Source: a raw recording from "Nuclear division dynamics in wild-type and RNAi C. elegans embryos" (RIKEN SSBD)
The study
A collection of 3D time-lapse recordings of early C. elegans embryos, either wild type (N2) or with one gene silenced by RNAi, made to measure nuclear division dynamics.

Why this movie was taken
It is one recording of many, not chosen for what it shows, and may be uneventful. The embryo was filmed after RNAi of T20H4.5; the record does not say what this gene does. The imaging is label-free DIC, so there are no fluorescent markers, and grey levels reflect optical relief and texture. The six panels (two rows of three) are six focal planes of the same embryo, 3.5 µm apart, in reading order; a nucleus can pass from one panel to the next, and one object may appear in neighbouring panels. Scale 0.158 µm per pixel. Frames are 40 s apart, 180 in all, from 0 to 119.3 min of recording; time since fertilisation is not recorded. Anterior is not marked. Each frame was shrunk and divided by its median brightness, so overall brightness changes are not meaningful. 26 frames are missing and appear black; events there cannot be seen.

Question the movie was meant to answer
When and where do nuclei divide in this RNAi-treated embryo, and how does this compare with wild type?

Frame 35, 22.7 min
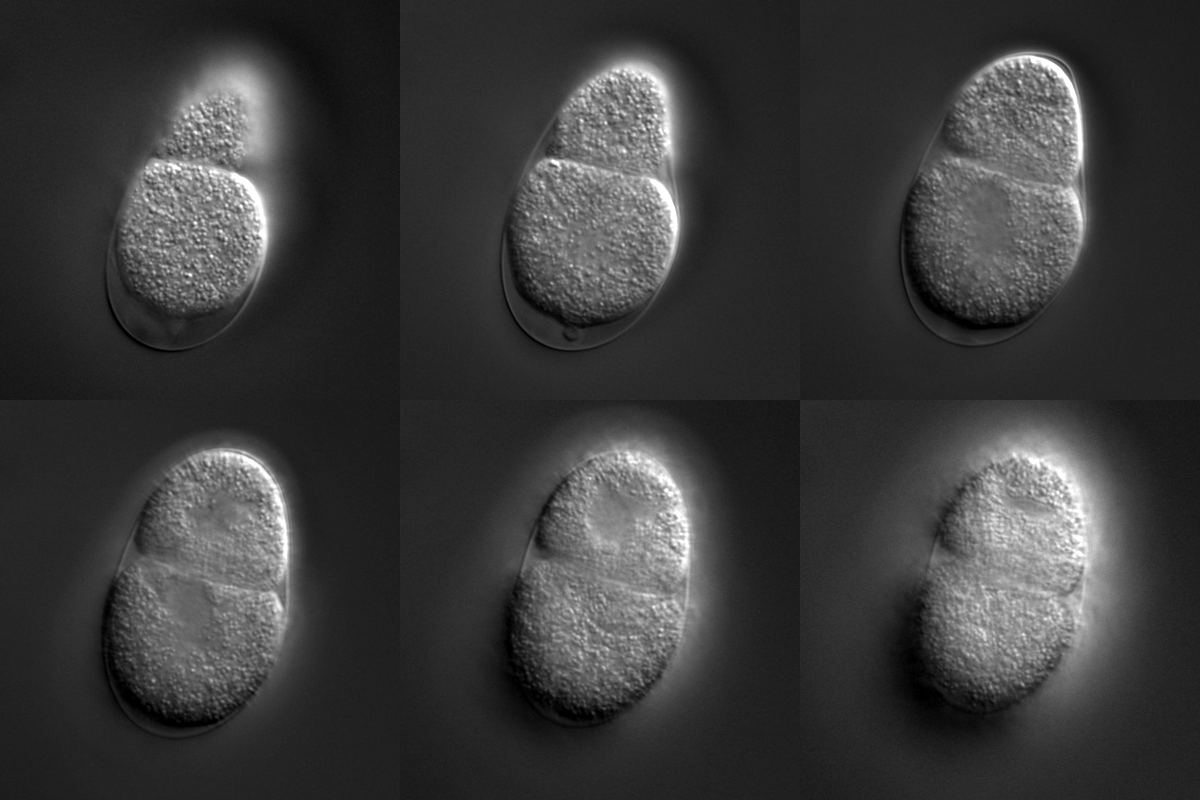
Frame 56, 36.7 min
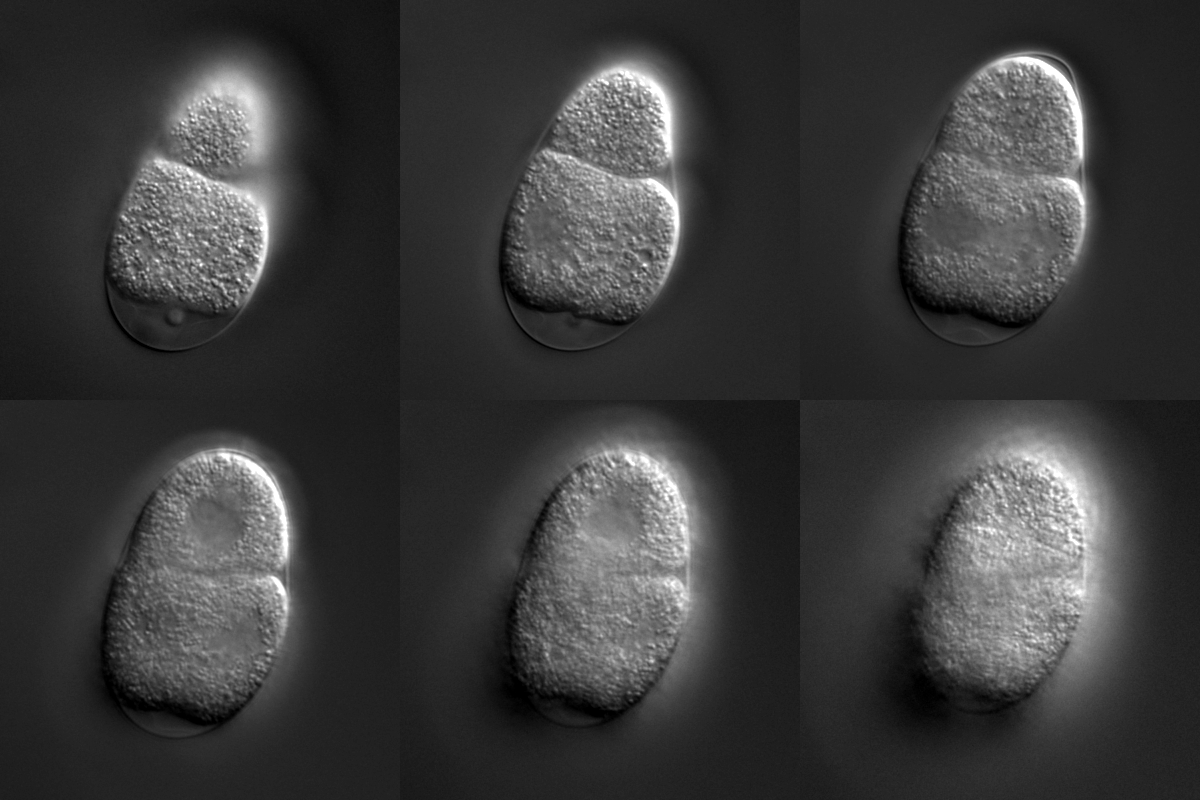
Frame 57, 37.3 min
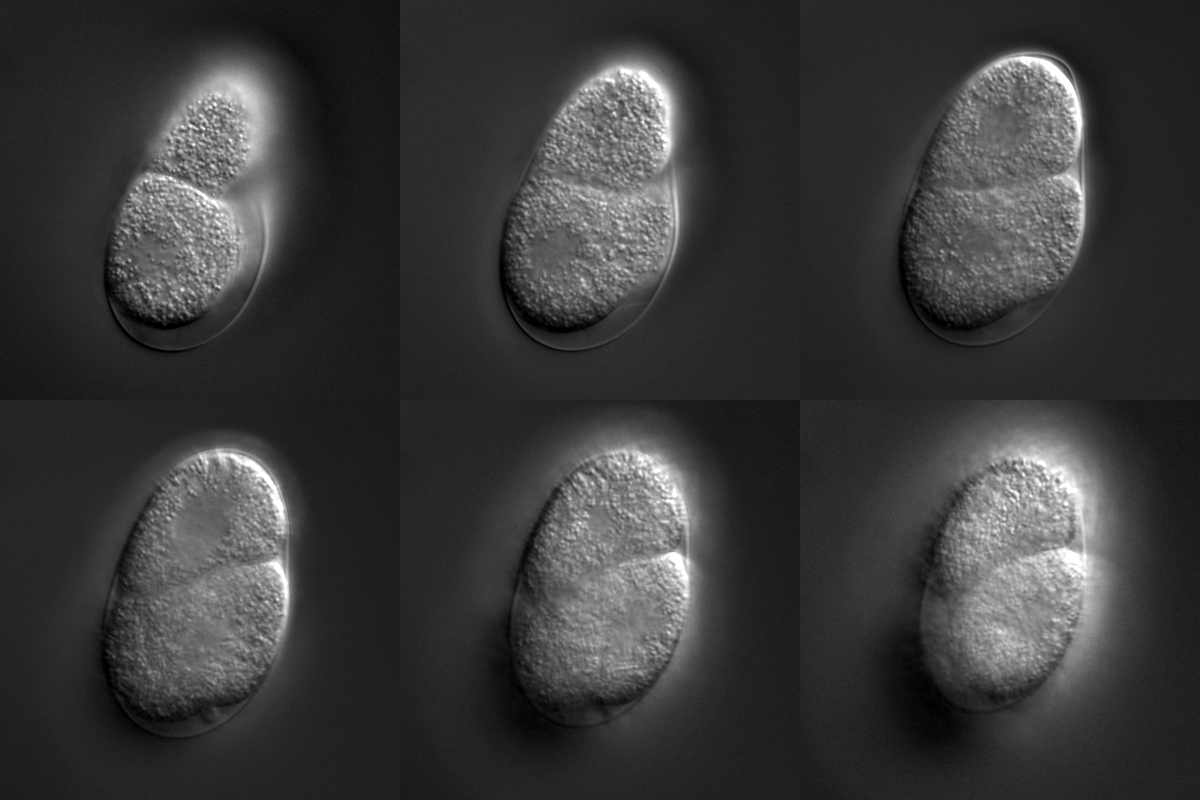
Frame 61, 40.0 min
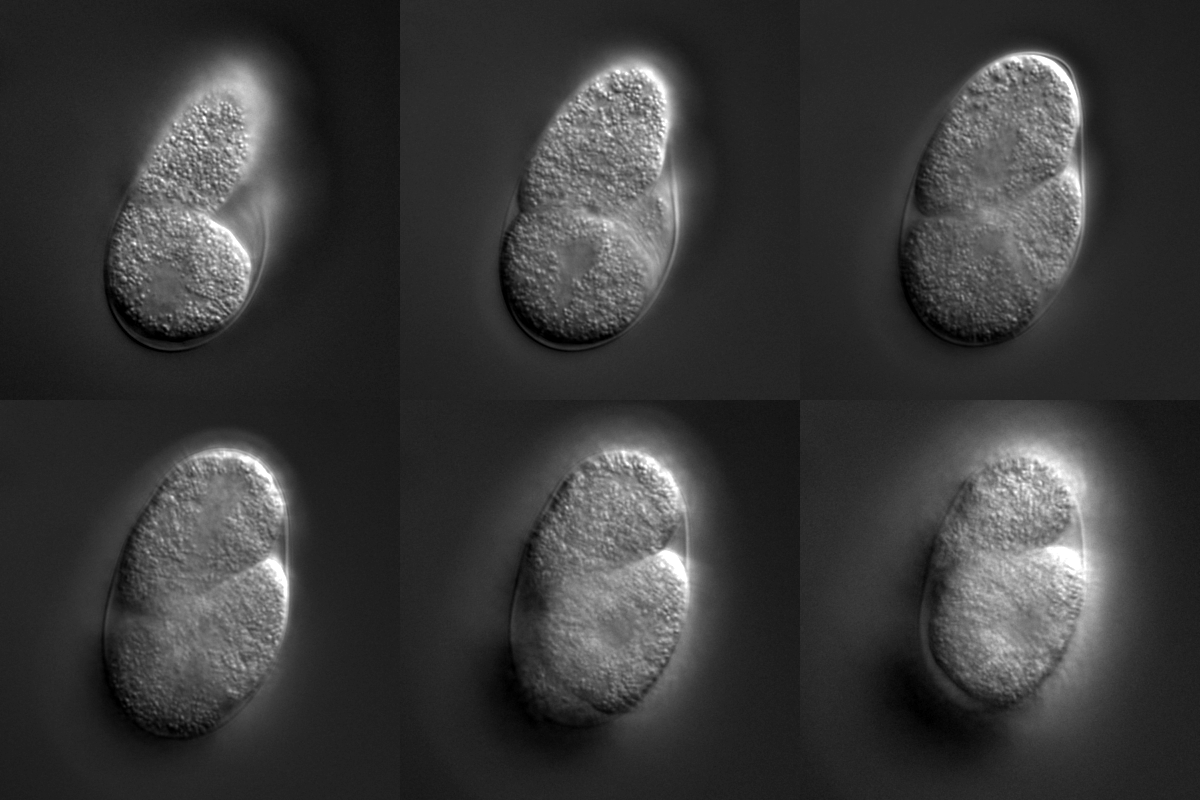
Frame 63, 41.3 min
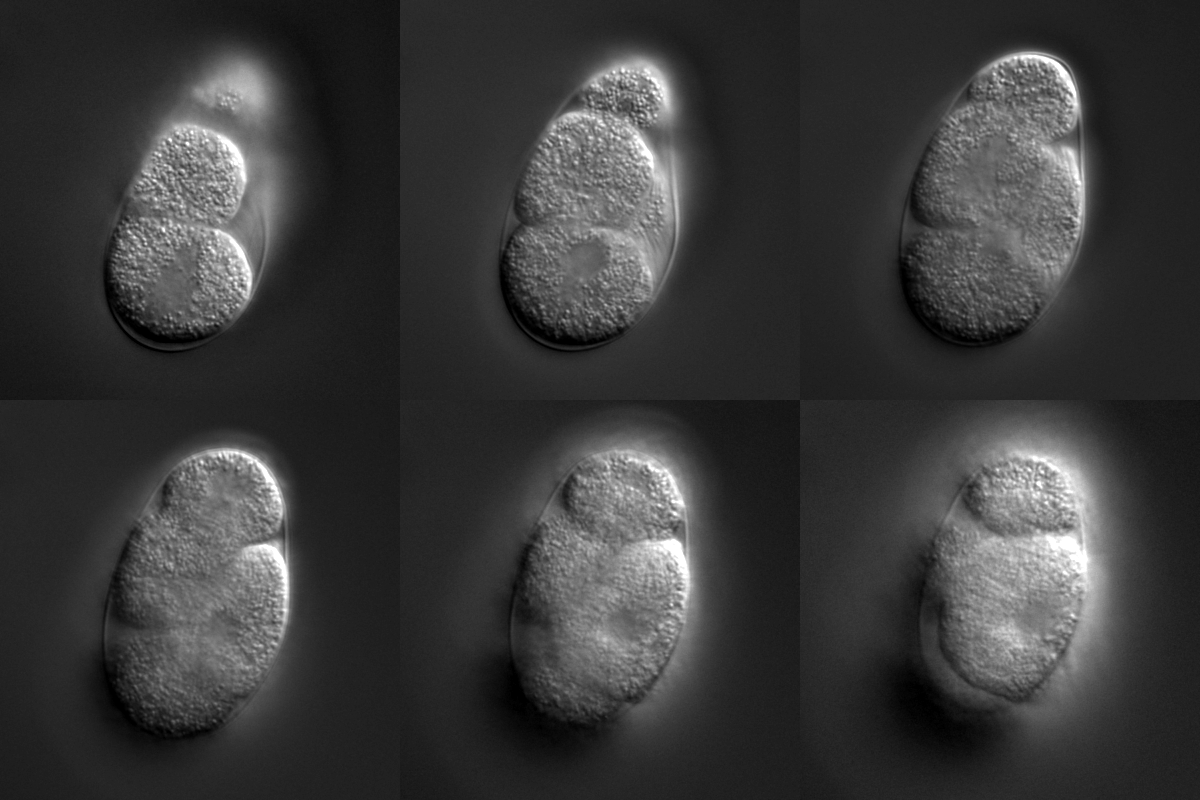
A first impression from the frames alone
AB cycles look stretched by nearly the same factor each round, mostly outside visible mitosis. Frames: successive AB-lineage furrows are about 21, 22, 23 and 25 min apart in the notes. Zygote envelope loss to first indentation takes only about 3.3 min. The wild-type comparisons in the notes are 14-15, 14, 15 and 17 min between furrows and 2-2.7 min for mitosis. Known: RNAi for this complex I gene is linked in the notes to partial embryonic lethality. Inference: the clock is scaled almost proportionally rather than failing progressively, which suggests a steady limit (ATP, nucleotide supply or simply temperature) rather than exhaustion of a maternal reserve.

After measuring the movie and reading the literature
Complex I RNAi embryos divide slowly, unevenly
Both worm embryos with a mitochondrial gene silenced divided about 1.6 and 1.9 times slower than four normal ones, but only one of the two kept the same slowing factor in every AB round, and temperature was not recorded.

What could not be tested comes first. There is no recorded temperature, no same-day wild type, no measure of knockdown and no ATP readout, so slowing is seen while its cause is inferred. The test that could be run, the second T20H4.5 embryo, went against a uniform stretch.

Early worm embryos divide on maternal supplies, so intervals between AB divisions report cell-cycle pace. In this movie the reader's numbers hold. P0, AB, AB2, AB4 and AB8 divide near frames 24, 56, 88.5, 122.5 and 160.5, giving 21.3, 21.7, 22.7 and 25.3 min. Wild type gives 13.2, 13.7, 14.7 and 16.8 min, from three or four embryos per round. The ratios are 1.61, 1.59, 1.55 and 1.51. Motion peaks alone, without eye readings, give 1.68, 1.52, 1.55 and 1.54. Mitosis is not measurably longer (1.08x by eye, 0.81-1.37), while AB interphase is 1.74x.

The second embryo is also slow, so slowing is 2 of 2 against 0 of 4 wild type. Its factor is not constant: 1.85, 1.82, then 2.26, and the late rise survives motion-only timing and leaving out each wild-type movie. EMS and P2 lags reach 2.8x and 2.3x, against only two or three wild-type values. A constant factor is therefore 1 of 2. Mitosis there is disputed: 1.60x by eye, near its 1.95x interphase, but 1.28-1.42x by a noisy texture timer. Mitosis is nominally less stretched in 2 of 2 and clearly so in 1 of 2.

Reduced complex I function, differing between embryos, is the best account (about 65%). T20H4.5 encodes a complex I subunit, and its RNAi lethality is reduced by a yeast enzyme that bypasses complex I. Temperature is the main rival (about 20%): with Q10 near 2.8 an offset of 4-6 °C would suffice. A single offset does not explain two same-date embryos with different factors, though drift could. A replication checkpoint is not favoured, since the P1-AB lag stretches only in proportion.

Projection, averaging and brightness scaling do not enter; missing frames cost about one frame against cycle delays of 10-28 frames. The source paper was not readable, and its tracks cover these stages. Slow embryonic development is known for clk-1 mutants, defective in ubiquinone synthesis. What is left as new is per-round timing in two embryos, which agree on slowing and disagree on its shape.

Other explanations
1. Lower recording temperature as the main cause, about 20%. For: no temperature is recorded, RNAi and N2 have different date stamps, and early cycles follow Q10 about 2.8 (PMC12394406), so 1.58x needs about 4 °C and 1.93x about 6 °C (my arithmetic). Against: two same-date RNAi embryos differ, and one changes factor mid-movie. Drift is not excluded. Unequal scaling of mitosis is not decisive, because phases also scale unequally with temperature in Xenopus extract.
2. Other causes (poor embryo health, mounting, light, or off-target RNAi), about 15%. For: the second embryo slows late. Against: 4 N2 embryos in the same format do not, and slowing is there from the first measured cycle.
The next two are routes by which any of these causes could act, so their odds are separate.
3. Replication checkpoint or nucleotide stress as intermediate, about 15%. For: interphase stretched more than mitosis; replication stress delays P1 more than AB (PMC5058509). Against: the P1-AB lag scales only in proportion, 1.57 and 2.0 against overall 1.58 and 1.93.
4. A progressively draining reserve: about 30% for the second embryo, under 10% for the main one.
5. Frame-interval error in the main file: unlikely. It would stretch everything uniformly, but mitosis is not stretched; the interval itself was taken from the metadata and not independently checked.

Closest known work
Nearest opened: PMC4463008. Same gene and RNAi; partial embryonic lethality reduced by NDI1. It scores hatching; the passages read give no division timing. Its wording is ambiguous on whether T20H4.5 is NDUFS8 or NDUFS6. Left as new: per-round AB timing in two embryos.
PMC5429816 (opened): clk-1 mutants, defective in ubiquinone synthesis, have slowed embryonic development. Same kind of effect, different gene, no per-round timing in the passages read.
PMC12394406 (opened): temperature scaling of early cycles, C. elegans included. No RNAi.
PMC5058509 (opened): replication stress delays early cycles cell by cell. Different perturbation.
PMC5181557 (opened): describes the dataset.
From memory, not tested: genome-scale DIC RNAi screens describe a slow-pace class with many mitochondrial genes, a likely direct precedent.

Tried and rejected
Texture-based nuclear clarity as a mitosis timer: threshold-dependent and noisy; kept as a weak second reading because it disagrees with the eye on the second embryo. First close crops were off-centre for several embryos. A missed earlier AB4 wave in the second embryo was considered: full-plane views of frames 104-159 show the four AB nuclei until about 145-150 and division at about 150. Selective P1 delay rejected: the lag scales with the rest. Artefacts: no projection or averaging is used (six separate planes); brightness scaling does not move event times; black frames keep their index and were skipped, costing about one frame; planes 3.5 µm apart can hide furrows out of focus, but not by the 7-17 frames at issue per cycle. Ten searches found no paper timing each round after T20H4.5 RNAi.

